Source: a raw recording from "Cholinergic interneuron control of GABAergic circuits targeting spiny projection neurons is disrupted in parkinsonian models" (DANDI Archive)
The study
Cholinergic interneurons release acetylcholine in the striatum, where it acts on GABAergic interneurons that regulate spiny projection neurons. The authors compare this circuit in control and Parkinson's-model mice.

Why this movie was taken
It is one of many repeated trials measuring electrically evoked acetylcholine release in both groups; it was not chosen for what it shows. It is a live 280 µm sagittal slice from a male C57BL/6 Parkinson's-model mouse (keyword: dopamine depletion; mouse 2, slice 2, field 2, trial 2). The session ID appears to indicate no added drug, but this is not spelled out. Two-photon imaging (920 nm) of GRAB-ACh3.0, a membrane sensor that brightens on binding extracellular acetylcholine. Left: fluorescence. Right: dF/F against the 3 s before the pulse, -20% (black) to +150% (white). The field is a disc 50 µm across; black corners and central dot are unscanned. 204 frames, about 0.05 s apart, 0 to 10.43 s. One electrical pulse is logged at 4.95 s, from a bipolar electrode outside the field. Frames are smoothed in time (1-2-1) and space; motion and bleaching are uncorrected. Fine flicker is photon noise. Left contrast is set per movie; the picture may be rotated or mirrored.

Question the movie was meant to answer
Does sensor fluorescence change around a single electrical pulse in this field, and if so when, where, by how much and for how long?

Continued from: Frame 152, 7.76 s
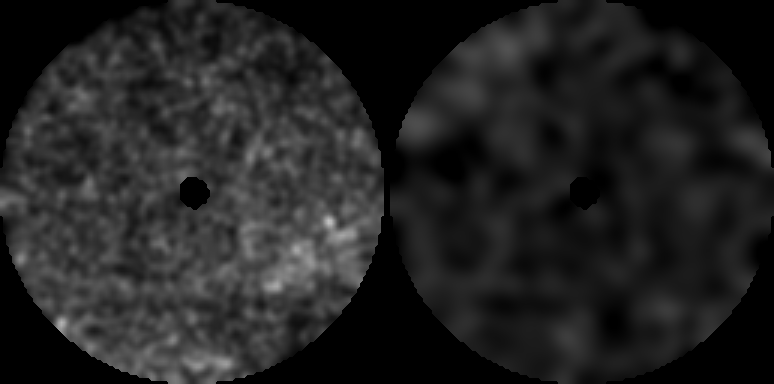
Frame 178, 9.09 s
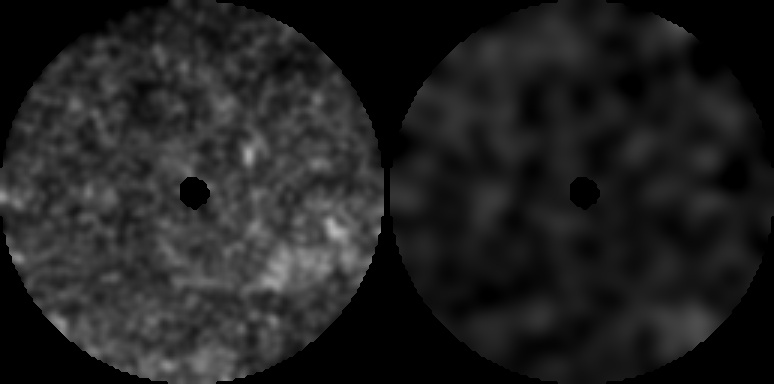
The neuropil stays at rest from about 2.8 to 4.1 s after the pulse. The cholinergic axons show no further shared volley, and extracellular acetylcholine shows no sustained field-wide rise or fall that the sensor can resolve. The dim area along the rim remains raised as a whole but is sinking, from about 10% above the field to about 5 to 7%, while the brightest patches within it keep changing place as noise would. Its slow decline over seconds is far slower than the evoked transient, so it is unlikely to be leftover acetylcholine from the pulse; small unsynchronised releases or a slow tissue or focus shift fit better. The mildly raised patch now beyond the dense membrane patch was absent 0.2 s earlier, so it is not yet an event.

A small spot between the centre and the rim stands out in some frames of the raw signal. It has been there at about the same contrast since the recording began and brightened with its surroundings during the response, so it is probably a stable fragment of sensor-bearing membrane rather than a new release site. The field now averages about 2% below its reference, a slow loss that fits bleaching.

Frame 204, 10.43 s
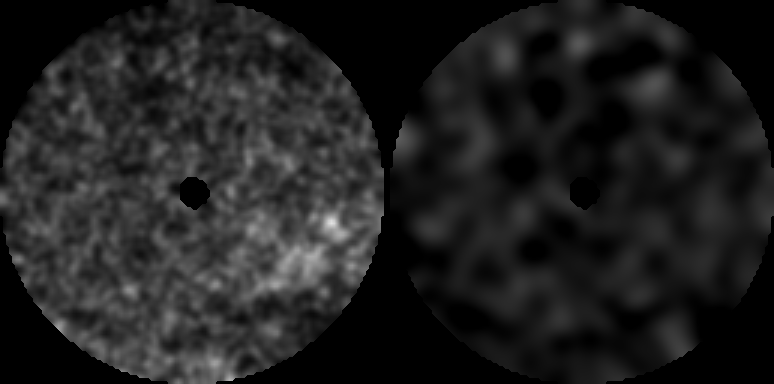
The neuropil stays at rest from about 4.1 to 5.5 s after the pulse, with no further shared volley from the cholinergic axons. The field drifts to about 2.5% below its reference, probably from bleaching. The raised patch beyond the dense membrane patch is fainter 0.2 s later and then gone, so it was probably noise. The dim area along the rim is still about 5% above the field. The sharper peaks and dips at 10.43 s probably reflect the recording's end, where smoothing has no later frame to average, rather than new release. The small spot between centre and rim keeps its place through the flicker and still does not look like a release site.

Overall, one pulse evoked one nearly field-wide acetylcholine transient: it peaked at about +70% on average within about 0.1 s, halved by about 0.27 s after the pulse and was essentially gone by 1 s. Release in this dopamine-depleted slice is therefore robust and brief, but whether depletion altered it requires control slices and repeated trials.

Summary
Cholinergic interneurons are sparse, but their dense axons supply most of the acetylcholine in this neuropil. Acetylcholinesterase limits how long it lasts. GRAB-ACh3.0 on cell membranes reports the balance of release and clearance, relative to an unknown tonic level. From 0 to 4.83 s the axons produced no resolvable shared release, though scattered firing could be hidden; a slow loss of about 6% over the whole recording is probably bleaching. Around the pulse logged at 4.95 s, sensor signal rose across nearly the whole field: +14% centrally at 4.88 s, probably smoothing bleed-through, then about +50% centrally at 4.93 s, and a field average of +61% at 4.98 s and +71% at the 5.04 s peak. The pulse probably fired many axons together. Decline began at 5.09 s, passed half of peak at about 5.22 s, reached +8% by 5.60 s and was essentially complete by 5.91 s. Enzymatic clearance and sensor unbinding probably both shaped this fall. Most of the neuropil then stayed at rest until 10.43 s, with no second volley; one dim rim area stayed slightly raised.

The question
Yes: sensor fluorescence rises after the single pulse. It peaks within about 0.1 s at +71% on average, with +60 to +85% over the middle half of the 50 µm field, halves by about 0.27 s after the pulse and is near rest by 1 s. The band beyond the dense membrane patch responds least. The movie answers clearly whether there is a change, and its approximate size and duration; 4.83 to 5.09 s show the rise and peak, 5.14 to 5.91 s the decay. It answers only partly on exact onset, limited to about 0.05 s by scanning and smoothing, and on where release occurs, because noise and overlapping transmitter hide individual sites. The centre leads the rim in the same way in other slices, so that order probably comes from the scan. One trial cannot show an effect of dopamine depletion: single trials in two other fields of this mouse peaked at about +21 and +67%, and one control field at about +55%.

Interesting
The band beyond the dense membrane patch, with its extension around the patch about a tenth of the field, reaches only about 60% of the average response and keeps that share, give or take noise, during the decay. Its rim pocket is dim and could be a cell body or vessel, but most of the band is as bright at rest as the field, so unresponsive sensor or fewer release sites are likelier there. I am fairly sure the response is weaker, but unsure why. Averaged trials, saturating acetylcholine and a structural dye would help separate these.

Sensor signal falls with a time constant of about 0.25 s, and one exponential describes it nearly as well as two, so any slower tail is only a few percent. Reported dimming times for this sensor are longer, 0.9 to 3.7 s (PMC9363114). Partial acetylcholinesterase inhibition should prolong the fall if clearance sets it, as an inhibitor did in other striatal slices (PMC13449880); brief agonist puffs followed by rapid washout would measure sensor unbinding.

A dim area about 9 µm wide at the rim stays about 10% above the field from the end of the response to about 8 s, then sinks to about 5%. It was at the field's level before the pulse. It could be slow local release, or a slight tissue or focus shift, since a control recording also shows local offsets after its pulse. Repeated trials with motion correction would tell.

No sustained field-wide dip or rebound follows the transient. Either the cholinergic cells do not pause strongly, or tonic acetylcholine occupies too little sensor to reveal a pause. I am fairly sure no large dip occurred, but unsure of the reason. Cell-attached recording of these cells during imaging would show any pause, and blocking the sensor with scopolamine would estimate tonic occupancy.

